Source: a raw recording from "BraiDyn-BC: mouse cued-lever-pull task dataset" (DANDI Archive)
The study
25 water-restricted, head-fixed mice learned over 15 sessions to pull a lever with the right forelimb within 1 s of a tone and hold it for water, while the dorsal cortex was imaged. The collection relates cortex-wide activity to movement and learning.

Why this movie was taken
It is one excerpt of many, not chosen for what it shows: training day 6 (57 of 90 trials rewarded), awake female VG1-GC#99, VGluT1-Cre::Ai162, 134 days old. GCaMP6s in excitatory neurons reports population calcium, imaged through the intact skull. Left panel: blue-excited fluorescence, fixed contrast. Right panel: blue minus violet dF/F against each pixel's 25th percentile in this clip, -8.7% (black) to +37.1% (white); some blood-flow signal remains on vessels. Olfactory bulbs top, visual cortex bottom, left hemisphere left. 199 frames, 0 to 59.4 s, about 0.3 s apart, each averaging 9 raw frames, so faster events are blurred. No spatial scale. Tone (0.2 s) at 3.9 s, followed by a successful pull; water at 4.1 s. Pulling bouts include 4.0-11.4, 13.3-15.2, 20.6-21.7, 25.1-26.6, 29.8-32.4, 42.9-45.3 and 50.7-53.5 s; lick contacts accompany many bouts.

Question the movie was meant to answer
Does activity across the dorsal cortex change around the tone, lever pulls, licking and water, and if so where, when and how similarly in the two hemispheres?

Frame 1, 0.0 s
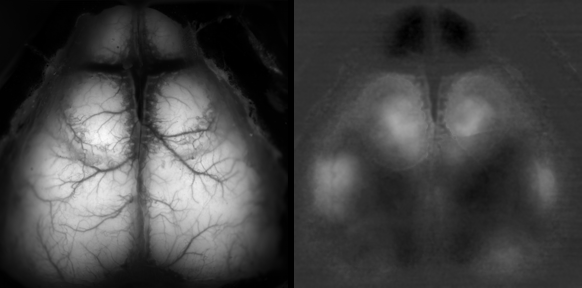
The mouse's dorsal cortex is already active, and unevenly so, almost 4 s before the tone. Its excitatory neurons carry GCaMP6s, which brightens when spiking and synaptic input raise calcium, so each pixel sums many cell bodies, dendrites and axons, weighted toward the upper layers. GCaMP6s decays over several hundred milliseconds or more, so the signal outlasts the spikes.

The circuit normally links frontal motor areas, which plan and drive forelimb and tongue movements, with somatosensory areas that receive feedback from limbs and face. Callosal axons and shared inputs couple the hemispheres, although a right-forelimb pull should recruit left sensorimotor cortex most directly. The experiment asks how tone, pull, licking and water engage this network in a partly trained animal.

Now both frontal motor regions sit above their clip baseline, the left over a wider area, as do paired lateral patches, probably face-related or secondary somatosensory cortex, larger on the left. Medial parietal cortex stays near or slightly below baseline, with a weak focus in right posterior, probably visual, cortex. The olfactory bulbs lie below baseline, from low activity or imperfect blood-signal correction. A brief uncued pull with lick contact is recorded from 0.2 s, inside the 0.3 s that this frame averages, so the pattern probably mixes preparation and onset of that movement; whisking, posture or residual calcium from earlier movement may add to it.

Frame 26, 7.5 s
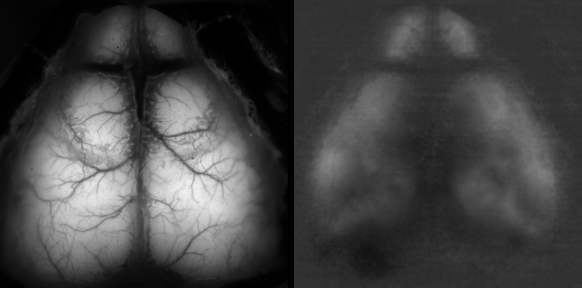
The cortex runs through two movement episodes, a brief uncued one and then the rewarded trial. The opening frontal activity spreads over nearly the whole dorsal cortex by 0.6 s, as the mouse makes a short pull and lick; medial frontal cortex peaks about 0.3 s before the parietal patches, and most activity is gone by 1.2 s. Both posterior, probably visual, areas outlast it while the rest dips below baseline, deepest near 2.1 s, and partly recovers by 3.6 s.

At 4.2 s, in the first frame after the pull begins at 4.0 s and water arrives at 4.1 s, excitatory populations switch on in anterolateral frontal cortex, lateral, probably face-related, cortex and paired medial parietal patches, perhaps hindlimb/trunk somatosensory. They peak near 4.5 s. Medial frontal cortex rises only briefly and is near baseline by 5.1 s, so this is not a return of the opening pattern. The parietal patches, stronger on the right, weaken by 7.5 s, leaving anterolateral bands. These bands outlast the lick contacts, which pause after 6.3 s while pulling continues, so limb or other face movement probably sustains them too.

The lateral areas are stronger on the left and the parietal patches on the right, so this mixture suggests whole-body and mouth movement more than a left-dominated forelimb command, but tone, pull and water fall too close together to separate. The bulbs rise about 1 s after the pull begins, perhaps through sniffing or residual blood signal.

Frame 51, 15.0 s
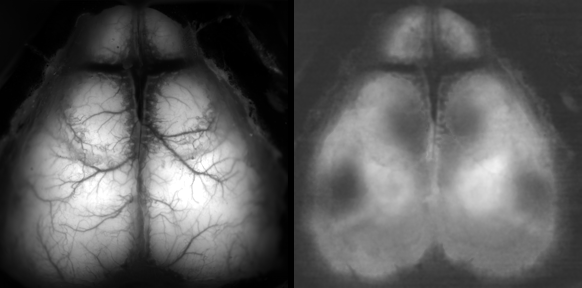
Cortical excitatory activity follows the movement bouts: it persists through the long pull, collapses in the pause, then rebounds with the next bout. Until about 10.5 s the activity is moderate and bilateral. The medial parietal patches strengthen again by 8.1-8.4 s, more on the right, just as lick contacts resume at 7.9 s, and a focal right, probably forelimb somatosensory, peak appears at 10.2-10.5 s.

At 10.8 s, still within the pull, medial frontal cortex and paired lateral, probably face or whisker, cortex surge together while parietal and visual cortex stay low, close to the pattern at 0.0 s. The surge fades by 11.7 s and could mark a new face, whisker or posture movement near the end of licking.

At 12.6 s, between bouts, frontal and somatosensory cortex drop well below baseline in both hemispheres while visual cortex is largely spared. Withdrawal of movement-related drive and sensory feedback probably contributes, though incompletely corrected blood signal could deepen the dip.

Frontal cortex leads the recovery at 13.2 s, as the 13.3-15.2 s bout begins, and by 13.8 s nearly all dorsal cortex is active. By 15.0 s the parietal patches dominate, again stronger on the right, while medial frontal and lateral, probably whisker, patches stay low. No tone sounds here, so movement or arousal suffices. The right bias again argues against a purely left-sided forelimb command. The midline brightening at 13.5-13.8 s follows vessels and is probably blood signal or motion.

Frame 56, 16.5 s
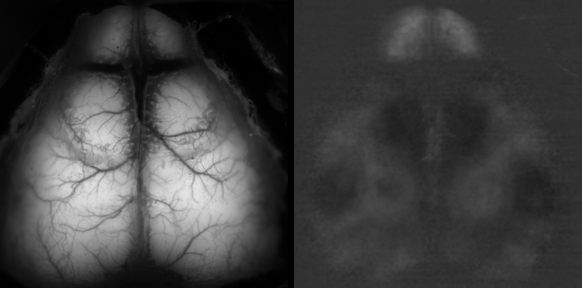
Excitatory activity across the dorsal cortex shuts down soon after the pulling bout ends at 15.2 s. The parietal patches outlast the bout slightly, the right still strongest at 15.3 s, then the whole network falls together, most steeply from 15.6 to 16.2 s. GCaMP6s itself decays over about this time, so population firing probably dropped abruptly around or just after the end of the bout, as movement drive, limb feedback and perhaps arousal declined.

The collapse is not uniform. At 15.9 s the left lateral, probably whisker, patch rises as its surroundings fall, nearly erasing the contrast; a brief whisker or face movement could explain this, but none is listed. By 16.5 s both lateral patches and medial frontal cortex are below baseline, while parietal cortex is only slightly above it, the left patch with a dim centre.

The olfactory bulbs stay elevated, so they do not follow the cortical shutdown; continued sniffing or residual blood signal could sustain them.

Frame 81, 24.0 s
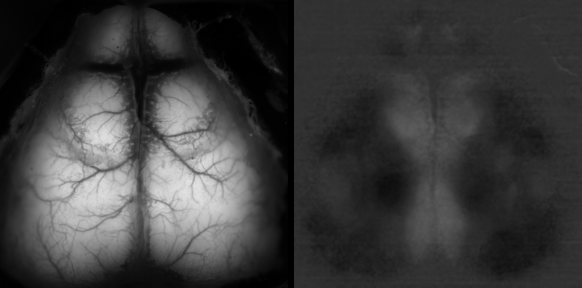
Excitatory cortex goes through two more bilateral surges, each with a short pull and lick, then switches to a different, midline network. The first grows from 16.8 s with the 16.6-17.2 s pull and by 17.7 s fills anterolateral frontal and parietal cortex. It holds until 18.6 s, over a second after the lever is released, so continued movement, limb feedback or arousal must sustain it; the left whisker-like patch stays low. It fades by 18.9-19.2 s, and the single brief pull at 19.2 s brings no clear new surge. At 20.4 s only anterolateral bands and weak posterolateral patches stand slightly above baseline, just before the 20.6 s bout, perhaps preparation or mouth movement. By 21.6 s the second surge is strong, with a focal right, probably forelimb, somatosensory peak and a more lateral left, probably face, one. It collapses by 22.8 s.

At 23.7-24.0 s, between bouts, medial frontal and retrosplenial cortex rise together while lateral somatosensory cortex is still below baseline but starting to recover. In awake rats, cingulate and retrosplenial cortex can belong to one default-mode-like network [PMC3220684], so this may be an internally driven state, though preparation for 25.1 s or an unrecorded movement is possible.

The bulbs peak near 22.2 s, while the cortex is falling, so they run later, perhaps through sniffing or residual blood signal.

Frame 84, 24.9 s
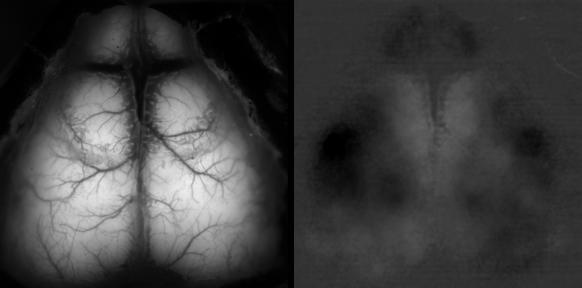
The midline network comes apart within a second: both medial frontal and retrosplenial cortex fade almost to baseline, then medial frontal cortex rises again around the start of the 25.1 s pull. By 24.3 s lateral frontal and somatosensory populations have fallen steeply in both hemispheres, as the midline signal fades. The dip stays deep through 24.6 s in anterolateral, probably face-related, cortex, which would fit reduced mouth or whisker drive, though imperfect blood correction could exaggerate it.

By 24.9 s both medial frontal areas are rising again, and much of posterior and right parietal cortex recovers, while the lateral patches, especially the left, remain suppressed. The gap between the two midline rises argues against one sustained preparatory ramp from 24.0 s. The second could be motor preparation or rising arousal, but its 0.3 s frame includes the first 0.1-0.2 s of the pull, so onset activity may account for it. Recovery is not left-biased, as a purely right-forelimb command would predict.

The bulbs sink slightly below baseline as cortex recovers, again keeping separate timing.

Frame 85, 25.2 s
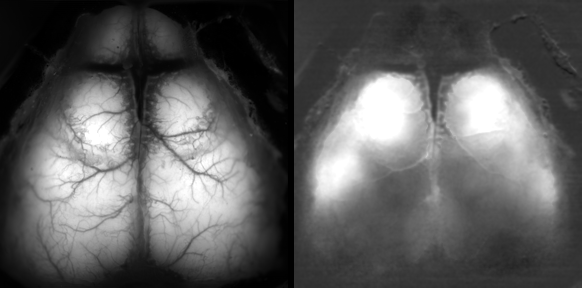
Frontal excitatory populations fire in a strong, nearly synchronous burst as the 25.1 s pull begins and the mouse starts to lick at 25.3 s. Within one frame both frontal motor regions jump from barely above baseline to the display limit, and both brighten by roughly a third even in the uncorrected fluorescence, so blood correction did not create it. Because GCaMP6s rises slowly, such a steep change implies many neurons recruited together.

The left saturates over about twice the area of the right, and left lateral, probably face or forelimb somatosensory, cortex rebounds most, having been the most suppressed. This bias suits a right-forelimb pull better than earlier surges did, although strong right activity suggests that mouth or postural movement contributes. The medial parietal patches and visual cortex stay much weaker, so this is not the earlier parietal pattern. Motor command and limb feedback cannot be separated at this frame rate.

An abnormal interictal-like discharge is an alternative, since some GCaMP6 lines show them as large, brief flashes; they were common with Emx1-Cre and Ai93, and rare or absent in the Slc17a7 (VGluT1)-Cre crosses tested, which did not include this one [PMC5604087]. Vessel and skull outlines suggest a slight jolt, but cannot explain the broad rise.

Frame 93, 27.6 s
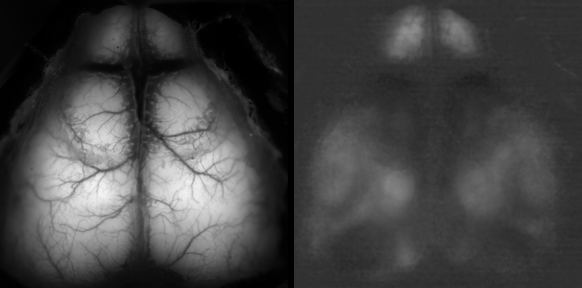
Activity passes from frontal cortex to parietal cortex while the pull is still under way, so the frontal burst marks pull onset rather than the whole movement. The burst is still strong at 25.5 s but has largely decayed by 26.1 s, half a second before the bout ends. Much of that fading could be GCaMP6s decay after a brief volley. The medial parietal patches emerge as it fades, probably driven by limb and trunk feedback or postural adjustment. This organised sequence, seen in the previous long bout from 13.2 to 15.0 s, modestly favours movement-related activity over an interictal discharge without excluding it.

The right parietal patch leads at 26.1 s, the two are similar by 27.0 s, and the left leads at 27.6 s. The right bias noted earlier is therefore not fixed and probably follows body side or posture. The whisker-like patches join the opening burst but fall out of the pattern faster than their surroundings, the left almost to baseline by 26.7 s; by 27.6 s, after the bout, the left has risen again toward its surroundings, as it did at 15.9 s. Medial frontal cortex returns to baseline, while the bulbs climb to a peak at 27.0 s, again lagging cortex.

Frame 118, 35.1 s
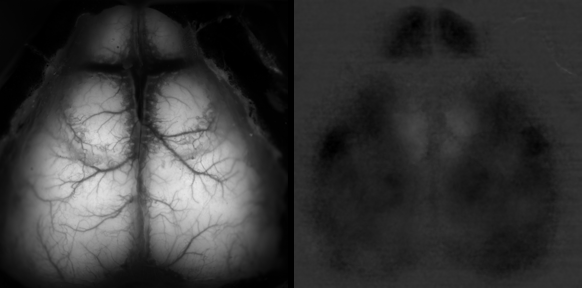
The cortex repeats the frontal-to-parietal sequence with the 29.8-32.4 s pull, so this order is probably a regular part of the movement, and an interictal discharge becomes less likely. Anterolateral populations are strongly suppressed at 28.8 s. Medial frontal cortex rises first, at 29.4 s, before lever or lick contact, which fits motor preparation or arousal. By 30.0 s both frontal motor areas and lateral somatosensory cortex are active while parietal cortex lags by more than half a second. This onset is nearly symmetric, so the left bias at 25.2 s is not a consistent pull signature.

By 31.2 s medial frontal activity has dropped, and the parietal patches and visual cortex are high. They remain active at 32.7 s, just after the bout, probably reflecting limb or trunk feedback, arousal and GCaMP6s decay. By 33.9 s the whole cortex is at or below baseline.

From 34.5 to 35.1 s medial frontal cortex alone stays weakly above baseline on both sides while lateral cortex is suppressed. No pull or lick is recorded here, so this resembles the rise at 29.4 s and could be early preparation or simply weaker suppression.

The bulbs again lag cortex, bottoming out last.

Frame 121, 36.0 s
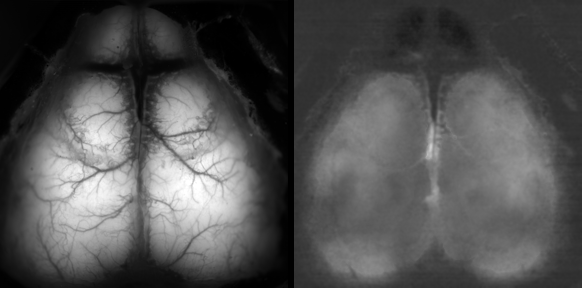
Excitatory cortex flips from suppression to a broad bilateral surge in about 0.6 s as the 35.7 s pull and 35.8 s licking begin. At 35.4 s anterolateral and parietal populations fall further while both medial frontal areas stay up. By 35.7 s activity strengthens in both frontal motor regions and appears in paired lateral, probably face or whisker, patches. By 36.0 s it has spread through anterolateral frontal, lateral somatosensory and visual cortex on both sides.

The medial parietal patches lag, as at the onset of earlier pulls. Early lateral recruitment suggests that mouth, face or whisker movement starts with the pull, and near-symmetry argues against a one-sided limb command, though it could also include startle-like arousal.

Medial frontal activity again precedes a pull, as at 29.4 s, so it may signal preparation or arousal for movement; in other mice pulling a lever for water, cortical activity predicts self-initiated pulls seconds ahead [PMC9671502]. The midline vessels brighten within one frame, probably from slight brain motion or blood signal, which cannot explain the regional sequence. The bulbs remain below baseline.

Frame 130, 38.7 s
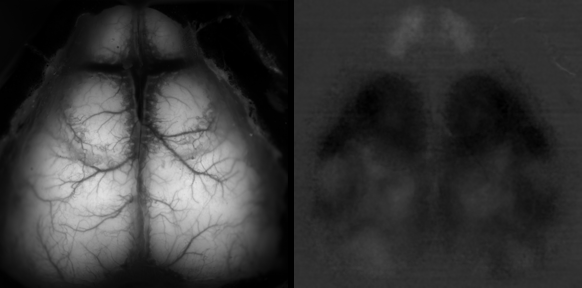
The cortex runs its whole frontal-to-parietal sequence with the 35.7-36.9 s pull, then a second frontal and lateral event after release, then shuts down. By 36.6 s anterolateral frontal and lateral populations strengthen while medial frontal cortex and both whisker-like patches lag, and the parietal patches emerge. The right parietal patch dominates until 37.2 s, starting along its lateral edge, which fits limb or trunk feedback weighted to the left body side. Left visual cortex stays about twice as active as right at 37.2-37.5 s, perhaps through one-sided visual input or arousal.

At 37.8 s, nearly a second after the pull ends, as parietal activity evens out, paired frontal foci stand out, probably secondary motor cortex, and lateral, probably face or whisker, cortex brightens with them on both sides. With no pull or lick recorded, their symmetry suggests a brief face, whisker or postural movement. Most activity is gone by 38.4 s, and by 38.7 s frontal cortex is deepest below baseline while the parietal patches linger faintly. Lost drive probably explains this, although delayed blood inflow, imperfectly corrected, could deepen it. The bulbs rise late and outlast the cortical surge, as before.

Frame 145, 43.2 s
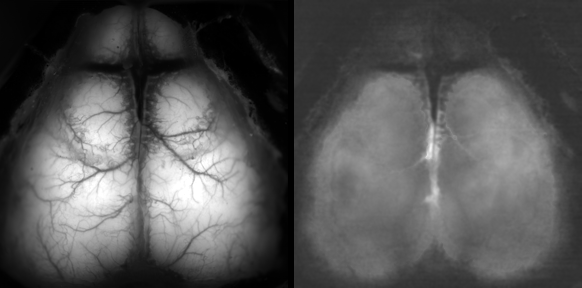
The cortex swings through another suppression-surge-suppression cycle with a brief pull and lick at 39.9-40.3 s, then activates almost everywhere as the 42.9 s bout begins. At 39.6 s lateral somatosensory populations are deeply suppressed on both sides, while medial frontal cortex stays near baseline. By 40.2 s excitation is broad and bilateral. By 40.5-40.8 s it has sharpened into anterolateral bands and medial parietal patches, probably orofacial and limb or trunk activity, and by 41.7 s it has collapsed, so even a 0.4 s pull drives the full cycle.

At 42.6 s medial frontal cortex rises weakly, more on the right, before the next pull, favouring preparation or arousal. At 42.9 s, as pull and licking start, frontal and lateral cortex are active and retrosplenial cortex is rising, while parietal cortex is only beginning to rise and visual cortex is still at baseline. By 43.2 s frontal, somatosensory and visual cortex are all active, nearly symmetrically. This pull therefore keeps the frontal lead, but lacks the left bias of 25.2 s.

The midline vessels flip from dark to bright, probably through brain motion or blood signal at movement onset, which may also inflate the cortical rise. The bulbs peak late, near 41.1 s, then dip.

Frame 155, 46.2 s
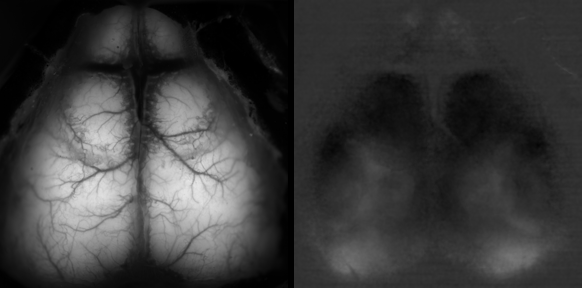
Cortical activity narrows to the movement-related areas during the pull, then shuts down from front to back. By 43.8 s medial frontal cortex and both whisker-like patches have fallen out of the uniform activation, leaving anterolateral bands and medial parietal patches, so the near-global onset was brief and probably arousal-like, with some motion and blood signal. The left parietal patch leads until 44.1 s, which suits feedback from the right body side, but the right has caught up by 44.7 s.

Frontal cortex drops to baseline by 45.3 s, as the bout ends, and below it by 45.6 s, while the parietal patches persist. Motor drive therefore probably stops before limb feedback fades. By 46.2 s frontal and lateral somatosensory cortex are deeply suppressed on both sides, and only visual cortex remains clearly active, perhaps through its own visual input or lingering arousal; uncorrected blood signal could exaggerate the anterior dip.

The bulbs peak near 44.7 s, before cortex shuts down, and fade by 46.2 s, so their lag is shorter than before.

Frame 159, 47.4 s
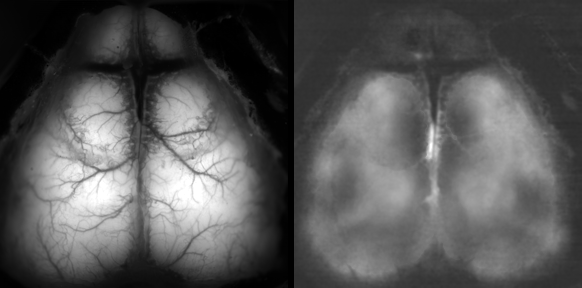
The cortex runs the same frontal-and-lateral-first surge as at 35.4-36.6 s with the pull and licking that begin at 46.9 s, so this looks like a repeatable movement onset. At 46.5 s suppression deepens in anterolateral and lateral cortex while medial frontal cortex recovers toward baseline without rising above it, so not every pull has a medial frontal lead before it starts.

By 46.8 s both frontal motor regions and paired lateral, probably face or whisker, patches switch on together, while the parietal patches remain quiet. By 47.1 s excitation covers most of the dorsal cortex, and by 47.4 s the parietal patches have emerged and medial frontal cortex lags. Darker whisker-like patches now stand out just medial to the early lateral foci; their signal has levelled off rather than fallen while their surroundings kept rising. The early foci and the dark patches are therefore probably neighbouring areas, such as face or outer whisker cortex beside central whisker cortex, and weak local drive or inhibition explains the contrast better than a spent volley.

Near-symmetry again argues against a one-sided limb command. The midline vessels brighten at onset, probably through motion or blood signal, and the bulbs stay low.

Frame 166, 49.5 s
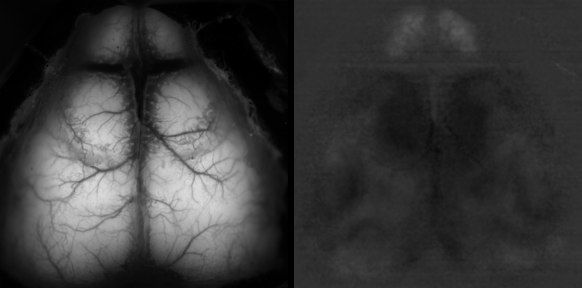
The cortex holds the movement pattern until the pull ends at 48.4 s, then shuts down on both sides. From 47.7 to 48.6 s excitatory populations stay active in anterolateral bands, medial parietal patches and posterior cortex, while medial frontal cortex and both whisker-like patches stay low. Licking stops at 47.9 s without a drop in any of these areas, so limb or trunk activity, other face movement or arousal, more than tongue contact, sustains the plateau. The midline vessel signal is gone by 48.0 s while cortex stays bright, so motion or blood signal there cannot account for it.

The fall is steepest from 48.6 to 49.2 s, about as fast as GCaMP6s decays, so firing probably dropped abruptly at or just after lever release. By 49.5 s medial frontal cortex is deepest below baseline and lateral cortex less so, the reverse of 39.6 s. Suppression therefore lacks a fixed spatial pattern; withdrawn drive, local inhibition or uncorrected blood signal could contribute.

The bulbs rise from 48.0 s and outlast cortex, restoring their usual lag.

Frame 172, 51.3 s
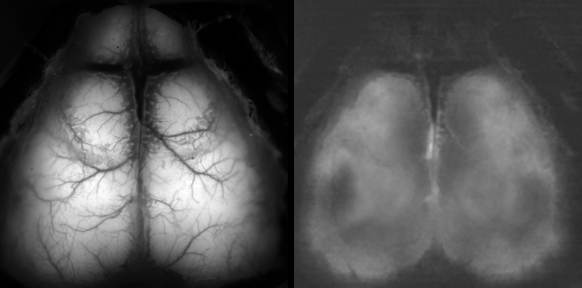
The cortex passes from deep bilateral suppression to pull-related activity through a midline-first route. Lateral somatosensory populations sink furthest by 50.4 s, while medial frontal cortex is less suppressed but does not rise before the pull.

At 50.7 s, as the bout begins, both frontal motor regions and retrosplenial cortex activate together while lateral and parietal areas lag. Retrosplenial coupling to frontal cortex can therefore accompany movement onset, so the midline pattern at 24.0 s need not be an internal state. Vessel signal from motion or blood probably inflates the midline, but not the separate frontal areas.

By 51.0 s excitation spreads laterally and backward. By 51.3 s medial frontal cortex fades slightly as anterolateral, parietal and visual areas strengthen, slightly more on the left in parietal cortex, fitting limb and orofacial feedback plus arousal. Unlike at 46.8 s, no early lateral focus appears, yet the whisker-like patches still end up below their surroundings, so their low signal does not depend on a preceding lateral volley. The bulbs dip, then recover toward baseline.

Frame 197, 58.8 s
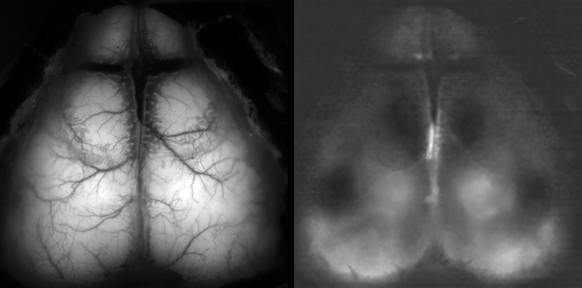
The cortex finishes one pull with a broad shutdown, shows a medial frontal event between pulls, then runs another pull. At 52.5 s, during the bout, excitatory populations fill the anterolateral bands and parietal patches, the left brighter, suiting right-limb feedback. By 53.7 s, just after the bout, most activity has collapsed and visual cortex lies below baseline, so the front-to-back order at 46.2 s is not fixed. The left lateral cortex now stands out, as at 15.9 s, perhaps from whisking or release from inhibition.

At 54.6-55.2 s medial frontal cortex surges on both sides with right-biased lateral, probably whisker, cortex, then returns almost to baseline by 55.8 s, before licking resumes at 56.0 s and pulling at 56.1 s. A whisker or face movement, or an aborted preparation, could explain it. At pull onset the parietal patches rise first, at 56.1 s, and frontal cortex follows by 56.4 s, so the frontal-to-parietal order is not obligatory. The pattern at 57.3-57.6 s is nearly symmetric.

After release, activity drains from frontal and lateral cortex while both visual areas climb to their highest level of the clip by 58.2-58.5 s. At 58.8 s, as the next pull and licking begin, medial frontal and whisker-like areas are low, while visual cortex and the parietal patches, especially the right, stay active. The midline vessels brighten at 56.1 and again at 58.8 s, each time with pull onset.

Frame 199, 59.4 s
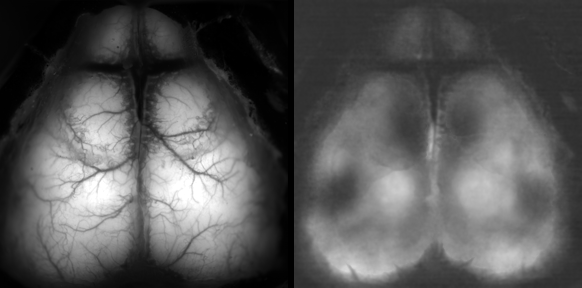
The dorsal cortex re-enters the movement pattern because a new pull and licking begin at 58.7-58.8 s. By 59.1 s excitatory populations in the anterolateral bands and lateral somatosensory cortex rise on both sides, and the parietal patches strengthen, the left catching up with the right. By 59.4 s the right-sided activity also extends forward and laterally into a separate focus, perhaps forelimb somatosensory cortex, which would suit left-limb feedback.

Medial frontal cortex and both whisker-like patches stay low, so this pull needs no midline-first or frontal lead; it starts on top of persisting parietal and visual activity, which may reflect feedback, visual input or arousal left from the previous bout. Midline vessel signal fades by 59.4 s as cortex brightens, making blood signal or motion an unlikely cause.

Across the clip, nearly every pull and lick bout brings a broad, mostly bilateral surge, with suppression between bouts; one tone trial cannot separate tone, water and licking.

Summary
The dorsal cortex of this mouse alternates between bilateral excitation and suppression over seconds, as GCaMP6s in excitatory neurons shows. Movement drive from frontal areas, feedback to somatosensory areas and arousal probably combine in each surge, because 14 of the 15 recorded pulling bouts bring one; only the single pull at 19.2 s does not.

Frontal and lateral populations were active at 0.0 s, with a brief uncued pull, and nearly the whole cortex by 0.6 s. After tone, pull and water, anterolateral and medial parietal areas switched on at 4.2 s; medial frontal and lateral cortex surged again at 10.8 s, and activity fell below baseline by 12.6 s. Later surges came with the pulls beginning at 13.3, 16.6, 20.6, 25.1, 29.8, 35.7, 39.9, 42.9, 46.9, 50.7, 56.1 and 58.7 s. Many began in frontal cortex and moved to parietal cortex, most clearly from 25.2 to 27.6 s, then collapsed within about a second of release. Smaller events fell between pulls: medial frontal with retrosplenial cortex at 23.7-24.0 s, frontal and lateral foci at 37.8 s, and medial frontal cortex at 54.9 s.

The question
Largely yes for pulling, no for the tone. Average cortical signal is about 9% above baseline during bouts and about 1% below it more than a second after a bout. Frontal motor areas rise before parietal patches in 9 of the 11 bouts whose rise could be timed, by roughly 0.1-0.8 s, but not on the cued trial or at 56.1 s. Anterolateral and medial parietal areas then dominate (26.1-27.6, 31.2, 43.8 s), and suppression follows (12.6, 38.7, 46.5, 49.8 s). The hemispheres are very similar: mirror sites correlate at about 0.97 over time. Lateral, probably face, cortex is usually stronger on the left; the left frontal bias at 25.2 s suits a right-forelimb pull, but parietal bias switches sides. Because licking accompanies nearly every bout, the movie cannot say whether the pull, licking, other body movement or arousal drives each area. One tone, followed by water within 0.2 s, cannot separate tone and reward, and 0.3 s frames blur their order.

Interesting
1. Medial frontal cortex rises or stays up before some pulls (29.4, 34.5-35.4, 42.6 s), not clearly before 46.9, 50.7 or 58.7 s, and also surges between pulls (23.7, 54.9 s). It could signal preparation or arousal; cortical activity predicts self-initiated lever pulls seconds ahead in other mice [PMC9671502]. Confidence is moderate for the pattern, low for its meaning. Align full-rate recordings to video-detected movement and pupil size, then silence this area.

2. Whisker-like lateral patches stay low while neighbouring areas are active (15.0, 47.4, 59.4 s). In a later anaesthetised recording of this mouse, right-whisker stimulation activated left lateral cortex including this patch, which supports its identity. Local inhibition or little whisker input could keep it low; superficial excitatory neurons in barrel cortex are hyperpolarised and fire sparsely compared with inhibitory ones [PMC10263341]. I am confident of the pattern, moderately of the identity, not of the cause. Track whiskers and image inhibitory neurons.

3. The olfactory bulbs follow the cortex by about 0.6-0.9 s, rising 0.6-1.1 s after pull onset, and often outlast it (16.5, 38.7, 49.5 s). Sniffing could drive them, or slow blood signal could remain; so regular a lag fits either. Confidence in a neural cause is low. Record breathing, and repeat with a calcium-insensitive fluorophore.

